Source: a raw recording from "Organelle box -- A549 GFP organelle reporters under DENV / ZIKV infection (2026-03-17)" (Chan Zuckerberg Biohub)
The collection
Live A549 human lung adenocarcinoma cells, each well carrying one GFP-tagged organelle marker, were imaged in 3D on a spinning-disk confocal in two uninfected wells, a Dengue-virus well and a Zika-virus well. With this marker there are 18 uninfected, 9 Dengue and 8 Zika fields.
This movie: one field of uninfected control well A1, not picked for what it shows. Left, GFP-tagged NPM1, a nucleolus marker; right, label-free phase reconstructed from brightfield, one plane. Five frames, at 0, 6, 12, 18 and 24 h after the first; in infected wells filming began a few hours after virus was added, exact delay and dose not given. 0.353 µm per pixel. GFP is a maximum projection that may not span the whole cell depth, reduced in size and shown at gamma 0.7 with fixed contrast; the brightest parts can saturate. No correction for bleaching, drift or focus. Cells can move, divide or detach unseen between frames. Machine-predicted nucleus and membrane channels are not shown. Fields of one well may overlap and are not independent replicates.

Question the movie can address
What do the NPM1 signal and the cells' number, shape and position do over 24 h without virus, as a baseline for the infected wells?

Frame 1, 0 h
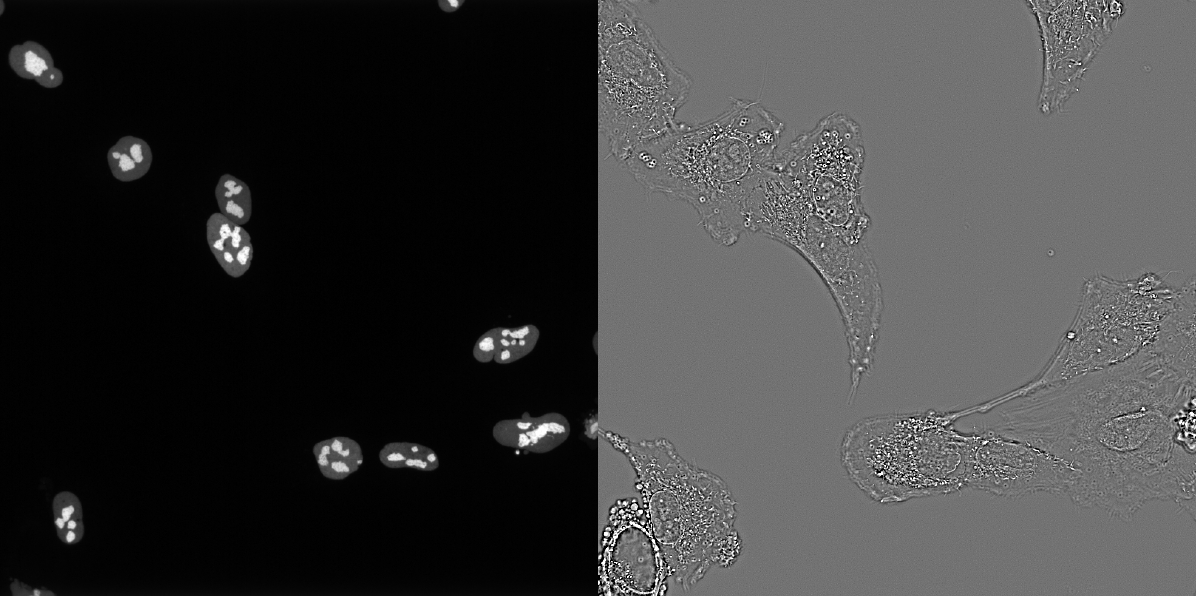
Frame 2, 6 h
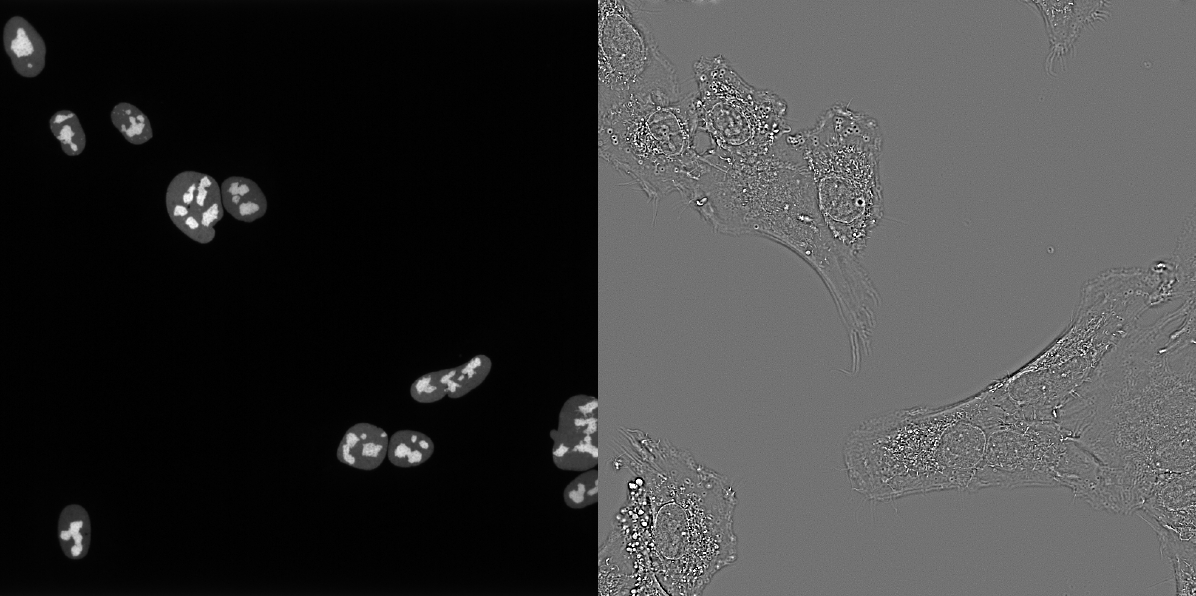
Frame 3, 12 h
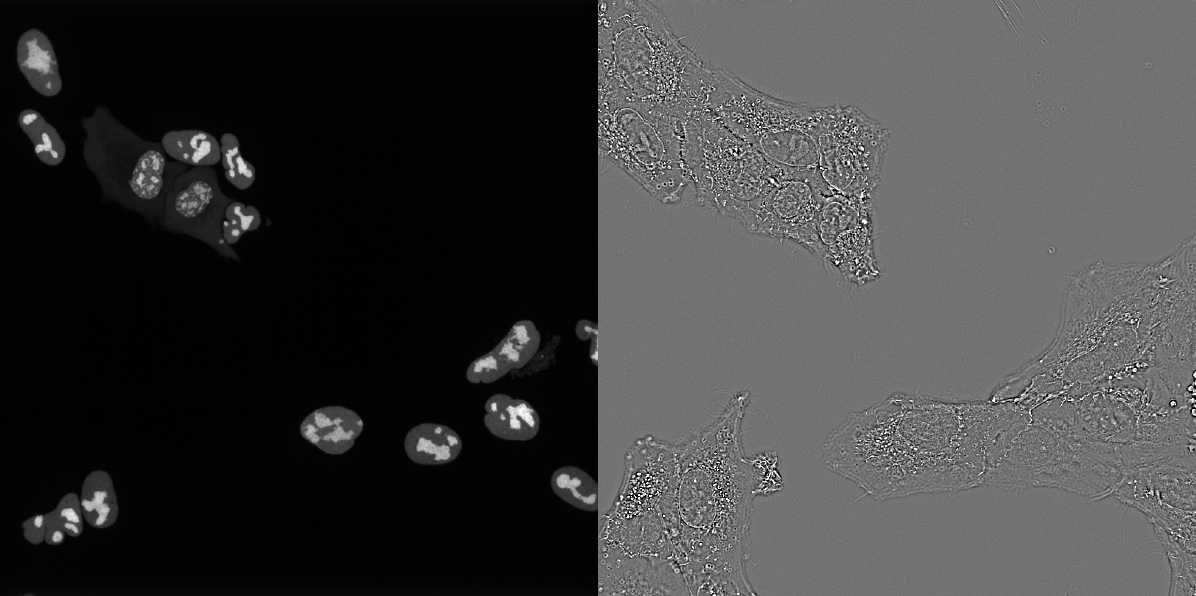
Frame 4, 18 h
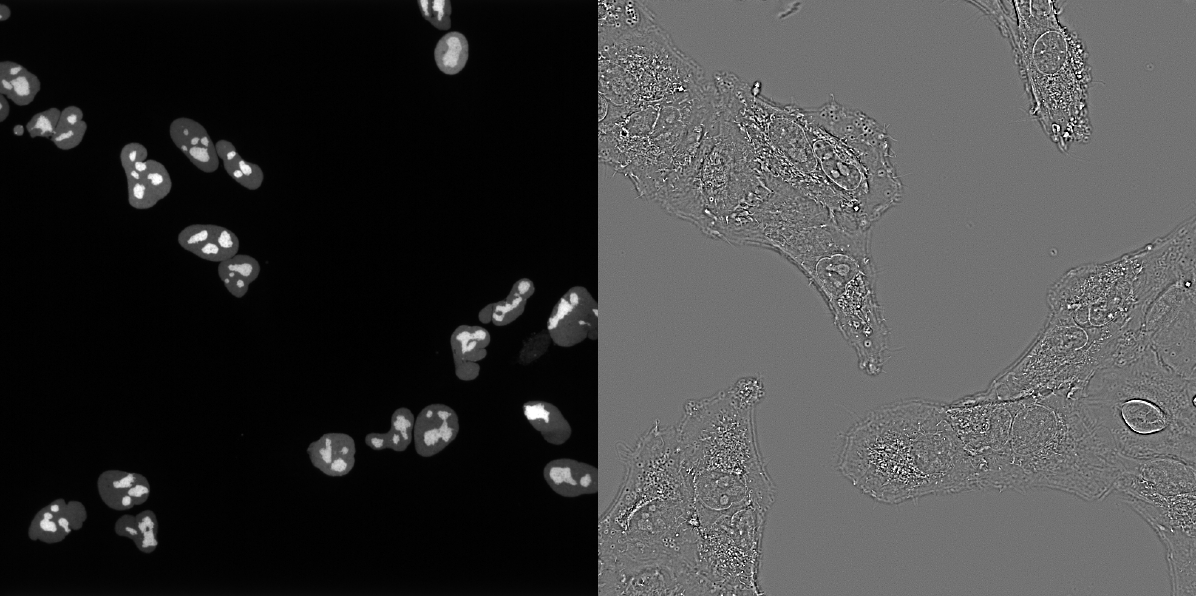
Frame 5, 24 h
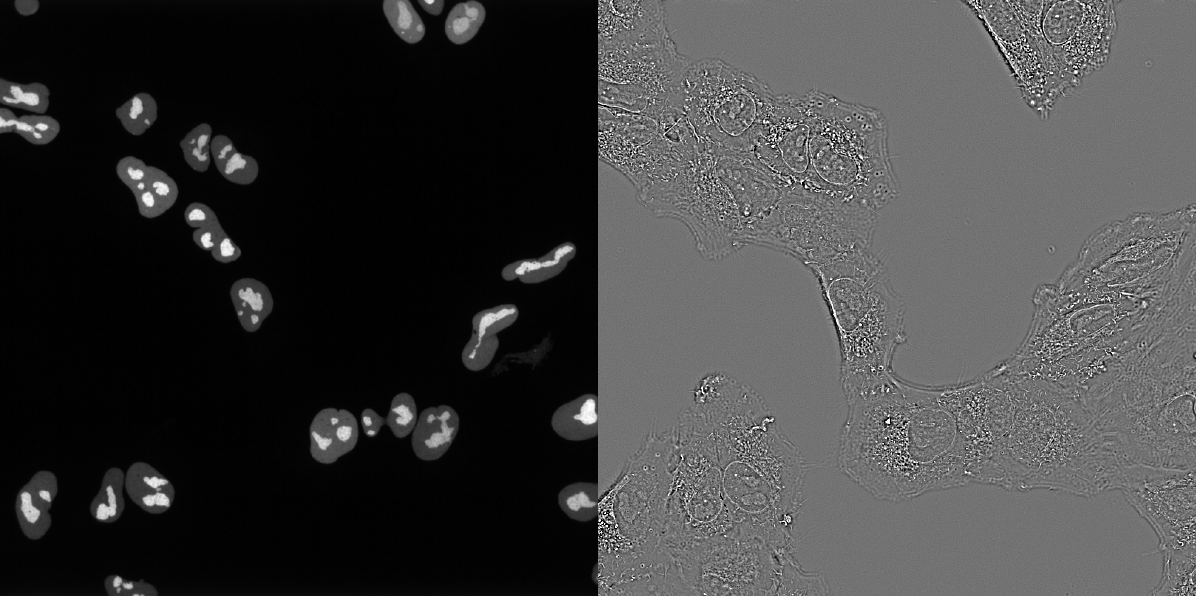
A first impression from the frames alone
A small two-lobed nucleus becomes two unequal nucleolus-bearing bodies joined by a thin NPM1-positive neck. Seen: at 18 h the nucleus has a larger lobe and a narrow side lobe, broadly continuous. At 24 h the side lobe is a separate-looking body with two nucleoli, joined by a faint pointed neck to a body with one large nucleolus. Known: chromatin bridges and nuclear buds occur in chromosomally unstable cells. Inference: the fragment probably carries active rDNA or captured nucleolar material and holds a soluble nucleoplasmic pool, so its envelope is probably at least partly intact. An interphase nucleus may be pinching into nucleus plus large micronucleus without mitosis, as no dispersed NPM1 is seen, though 6 h gaps could hide one.

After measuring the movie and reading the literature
A small nucleus pinches into an unequal dumbbell
In one uninfected lung cancer cell, a small nucleus with a broad side lobe at 18 h looks, 6 h later, like two unequal bodies that each hold nucleoli and taper to a very thin neck; whether they are still joined, and whether a division was missed, is not settled.

What cannot be tested comes first: the movie has no DNA or lamin label, no z-stack and a 6 h interval, so the link, the absence of mitosis and the mechanism stay open.

The description is right for one nucleus in two frames. At 18 h a small nucleus between two large ones has a side lobe on a neck about 5 µm wide. At 24 h the same slot holds two unequal bodies, one with one large nucleolus and one with two small ones, tapering to a very thin neck. The side body holds about 28% of the NPM1.

A maximum projection with blur can join separate nuclei, and the neck's brightness proves nothing: contact with an unrelated neighbour gives the same value. The shape is more telling. Three pixels from the saddle the bodies are 4-5 px wide, against 13.5-33 px in all 8 other faint contacts in four uninfected fields. A thin link fits better than a gap at all five blurs tried, but at the two largest blurs tapered tips with a sub-pixel gap come close. The bodies are therefore joined or recently joined, not proven continuous. Projection can also make a rotating lobed nucleus seem to pinch. The crop, contrast and gamma did not create the shape.

No cytoplasmic NPM1 of the post-mitotic kind surrounds the nucleus at either time (0.0019 against 0.029-0.037 in a just-divided pair). That signal clears in under 6 h, so an early mitosis could be missed. Total signal is a poor guide: two new daughters differ, about 306 and 191. I give about 70% to one interphase nucleus changing shape.

Two results oppose a simple pinch. The side part rises from 22% to 28% of the signal and from one nucleolus to two, so the constriction moved or the lobe grew or turned. And among three other necked nuclei followed tentatively, none visibly released a free body; in one Dengue-well nucleus the thin neck appears broad 6 h later. Reversible reshaping is a serious rival.

Origin in a faulty division at 12-18 h is about even. One dividing pair in a Dengue well is followed by two lobed nuclei, which shows plausibility only.

Budded or necked nuclei of some kind occur in 4 of 5 other movies, 2 of 3 uninfected; the exact sequence occurs in none. They belong to the baseline in the fields opened, so such a shape alone should not be called a virus effect.

The record has no paper. The nearest work opened, PMC3206950, shows interphase buds on a chromatin stalk. What remains is a larger body with nucleoli in one untreated A549 nucleus. Nucleoli on both sides suggest rDNA on both, but NPM1 cannot show that.

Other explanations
1) Two separate bodies at 24 h, about 25%: either just separated with a sub-pixel gap (not excluded) or unrelated nuclei touching. For: same saddle as unrelated contact. Against unrelated nuclei: taper 1 of 9, equal levels, lobe present at 18 h. 2) Unseen unequal mitosis soon after 18 h leaving a bridge, about 12%. For: 6 h gap, cytoplasmic NPM1 clears in under 6 h, bridges last about 10 h (PMC7347108). Against: already two-lobed at 18 h, total up only 27%, no cytoplasmic signal. 3) Rotation, flattening or reversible squeezing of a lobed nucleus, about 30% within the single-nucleus reading. For: in three other necked nuclei that I could follow tentatively, none visibly released a free body: the uninfected2_2 pair is still together at 12 h with no thin neck, the DENV_2 thin neck at 18 h appears broad at 24 h, and the uninfected1_5 bud is not seen at 12 h. 4) Release of a free micronucleus: not seen; filming ends. 5) Cell death, about 2%: smooth outlines and normal nucleoli. Rivals 1 and 2 overlap with each other and with an earlier pinch, so figures do not sum to 100.

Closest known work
Nearest, opened (passages): PMC3206950, time-lapse of interphase nuclear budding giving micronuclei on a thin chromatin stalk in COLO 320DM cells. Same: body on a stalk in interphase. Differs: coupled to cytoplasmic blebs, within minutes, lamin B1-negative, small DNA; here a larger body with nucleoli and no bleb seen. Left as new: only the size and nucleolar content of the body in one untreated A549 nucleus. PMC5527285 (opened, passages): interphase nuclear fragmentation without mitosis when actomyosin is released in PPP1R12A-depleted cells; A549 nuclei rupture on depletion. Differs: perturbed. PMC7347108 (opened, passages): bridges with median lifetime about 10 h, broken by actomyosin force. Differs: joins two daughters, induced. PMC10858565 (opened, passages): amitotic division in cisplatin-treated A549. Differs: drug, whole cells. PMC12863304 (abstract only): paclitaxel, interphase nuclear aberrations. PMC8015717 and PMC10097779 (abstracts only): nucleoli are built on acrocentric rDNA. My search on spontaneous A549 buds and bridges was refused, so their known baseline was not checked.

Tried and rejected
Saddle brightness as proof of a link: rejected. Proof of continuity by forward model: not reached; a sub-pixel gap survives at larger blur. Clean partition at the old neck: came out against. Newborn-daughter total of 318 as evidence against mitosis: withdrawn; the sister measured 191. Cytoplasmic NPM1 test: no signal, and it detects the visible post-mitotic pair, but it covers under 6 h. Progress to fission in other necked nuclei: none seen in 3 followed tentatively. Infected-versus-control rate: not attempted; few fields and unmatched density.

